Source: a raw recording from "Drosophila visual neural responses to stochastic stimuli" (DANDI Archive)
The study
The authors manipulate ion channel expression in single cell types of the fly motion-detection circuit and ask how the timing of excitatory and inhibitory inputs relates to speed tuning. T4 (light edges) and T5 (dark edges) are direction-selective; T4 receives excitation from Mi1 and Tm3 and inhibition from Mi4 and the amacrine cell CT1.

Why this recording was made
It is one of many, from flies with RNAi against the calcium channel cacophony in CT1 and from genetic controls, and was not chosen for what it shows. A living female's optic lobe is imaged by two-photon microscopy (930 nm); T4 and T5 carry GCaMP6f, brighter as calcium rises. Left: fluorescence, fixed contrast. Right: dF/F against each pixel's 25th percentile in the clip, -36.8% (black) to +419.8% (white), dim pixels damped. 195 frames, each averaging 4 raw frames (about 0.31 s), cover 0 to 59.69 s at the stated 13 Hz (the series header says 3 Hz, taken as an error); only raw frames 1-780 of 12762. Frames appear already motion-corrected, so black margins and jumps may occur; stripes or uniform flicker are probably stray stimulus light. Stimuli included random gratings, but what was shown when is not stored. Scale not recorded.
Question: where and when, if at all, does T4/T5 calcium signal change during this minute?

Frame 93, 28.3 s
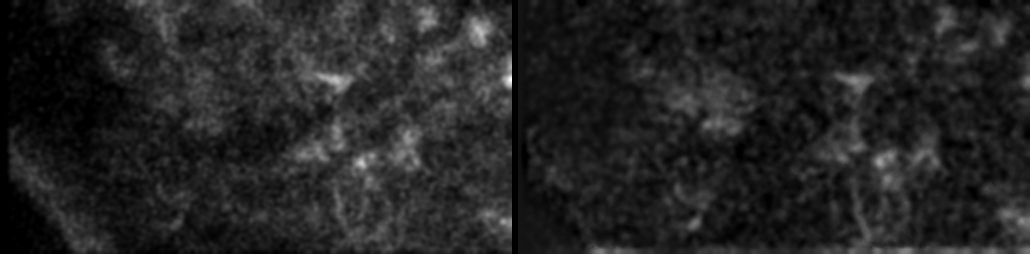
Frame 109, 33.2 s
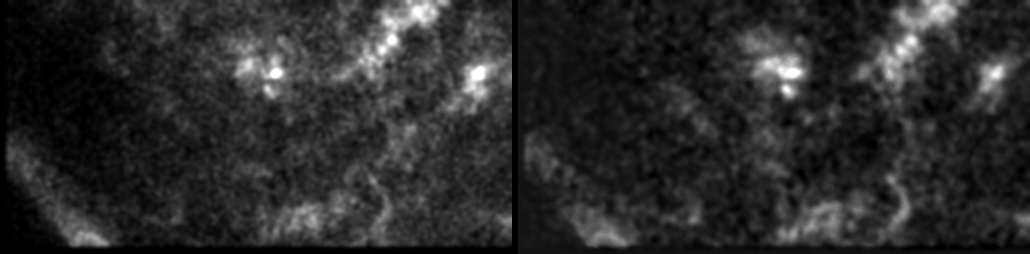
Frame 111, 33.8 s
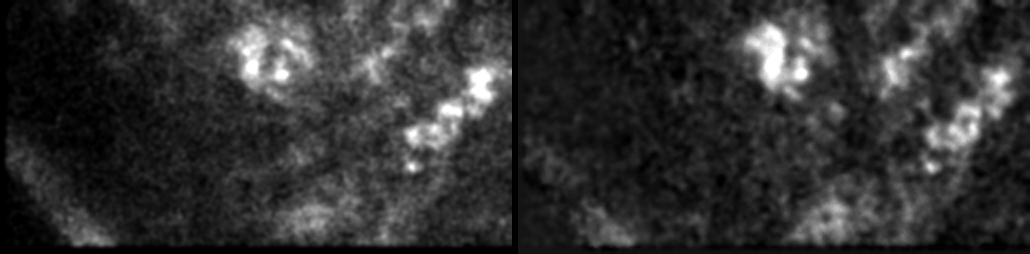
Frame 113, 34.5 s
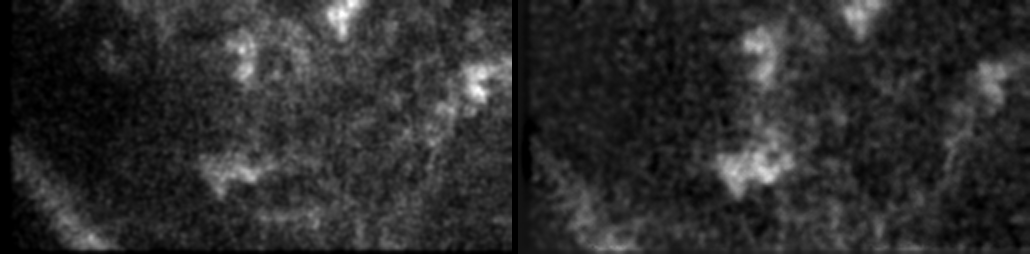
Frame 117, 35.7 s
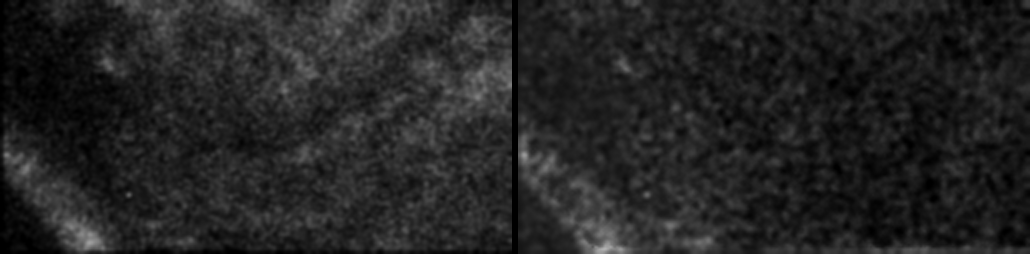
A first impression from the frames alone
The sustained upper-patch responses occur at the same point before two broad responses, so they may be time-locked rather than spontaneous. Seen: the patch appears at 28.0-28.3 s and again at about 52.6 s, also about 24.3 s apart, each time roughly 5 s before a broad response; neighbouring arbors are active when that response begins. At the matching earlier time, near 4 s, there is at most a faint rise nearby. The notes offer spontaneous activity as one cause. Inference: local drive in the stimulus sequence, or anticipatory or residual excitation in a few columns, fits this timing better. The missing first instance could mean that the stimulus had not begun. Most other flies are almost silent then (notes), so a retinotopic position unique to this field is plausible.

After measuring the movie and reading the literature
One patch lit up in two dark periods
In one of six flies, a small patch of motion-detecting neurons became active for about five seconds in two of three periods when the screen seems to have been dark, but two events cannot tell a stimulus-driven response from spontaneous activity.

What would settle this could not be done: later cycles, the stimulus log, a receptive-field map and a blank-screen control are all missing. The claim therefore stays at two events in three dark windows, in one of six flies.

The first reader saw a patch of T4/T5 processes light up twice, about 24.3 s apart, each time shortly before a broad response. That is correct. After registration the patch rises at 28.0-28.3 s and 52.6 s for about five seconds, over the same pixels (map correlation 0.86-0.87). Background-subtracted dF/F averages +3.3 and +1.6, against 0.01 in the first matching window. The onset lag is 24.3-24.6 s however the region is drawn.

The broad responses have an ordinary cause. Stray light shows the same slow brightening and darkening in all six flies, and activity sweeps over the main field during these ramps. I infer moving light and dark edges, a known opening for T4/T5 sessions (another laboratory). The patch belongs to the dark gap between a dark edge and the next light edge, so nothing need be anticipated.

Time-locking is not established. One window of three is silent, although no dark edge precedes it in the clip. The second event is weaker and two-humped, and its decay lag is longer, 24.7-24.9 s. Two random dark-window onsets agree within 0.4 s in 10-25% of cases. The patch box also rises briefly at 12, 35 and 47 s. In its favour, both events lie wholly in the dark (about 0.03 by random placement, computed post hoc), and no block in the other five flies recurs this way (0 of 1,150, against 3 of 230 here). That rarity makes the site unusual but equally shows no replication.

Nor is darkness a general gate. Sustained blocks occur in 0, 3 and 1 of six flies in the three dark windows, and also in bright plateaus in 3 of six.

Processing is an unlikely source. Averaging four raw frames cannot make a five-second local event; the fluorescence panel shows it without the 25th-percentile baseline; registration leaves it unchanged. Projection does not arise, as no depth projection is described. Excerpting matters most: 6% of the recording could make a chance pair look periodic.

The nearest opened paper, PMC8967382, reports sustained dark-preferring L3 responses, a possible but untested drive. The source paper could not be read. I favour intermittent local activity, and give a repeatable dark response about 25%, and the specific novel reading 15%.

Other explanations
1) Stimulus-locked, delayed or sustained dark response of a few columns (25%). For: onset lag 24.3-24.6 s against 24.4 s between dark windows; same pixels. Against: the first window is silent, though no dark edge precedes it inside the clip, so this is weak; it repeats in 0 of 5 other flies, although their fields and retinotopic positions may differ. 2) Darkness generally permits such activity. Against, and not supported across flies: first dark window 0 of 6 flies, second 3 of 6, third 1 of 6, while bright plateaus also hold sustained blocks in 3 of 6 (rec_15983058: 20 blocks in bright 2 against 6 in dark 2). It could hold for this patch alone. 3) Anticipation of the light edge (<2%): onset follows the previous darkening (to 10%) by about 2.5-2.8 s just as regularly. 4) Motion, focus, stray light or processing (<3%): local, several-fold above baseline, unchanged by registration, stray light flat at its minimum. 5) CT1 cacophony knockdown (<5%): recurs in 1 of 4 RNAi and 0 of 2 control flies, no group difference testable; one control has the most sustained blocks in dark 2 (91), though these outlast its dark-edge response.

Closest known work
Nearest: PMC8967382 (opened, passages). L3 lamina neurons give sustained calcium responses to OFF steps, strongest for the darkest stimulus. Same: sustained signal in the dark, in an input to the OFF pathway. Differs: lamina cells; not one recurring T4/T5 patch. PMC13211874 (opened, passages): T4/T5 sessions start with ON and OFF edges in four directions to select ROIs. Same: the inferred stimulus. Differs: another laboratory; passages read show no dark-period patch. PMC8371135 (opened, passages): Tm9 responds to OFF with sustained kinetics and resembles T5 in tuning. Differs: no local recurring patch in the passages read. A search for spontaneous adult optic-lobe activity returned nothing relevant. Left as new: only the two-event recurrence of a sustained T4/T5 patch in one fly, cause unknown.

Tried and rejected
Whole-field 24.3 s autocorrelation as proof of a strict cycle: 0.13 in this fly, inconsistent across flies, since ramps differ in speed. Patch autocorrelation peak near 44 s (0.74) is higher than any near 24 s; it pairs the short 12 s rise with event 2's late hump, using few samples. Darkness as a general gate: fails across flies even after stray-light removal; the earlier scan without it gave the same warning. Bottom and left borders of maps are registration artefacts. First registration script failed and was rewritten. The scan finds the patch itself, so silence in other2, other5 and other6 counts at that threshold.

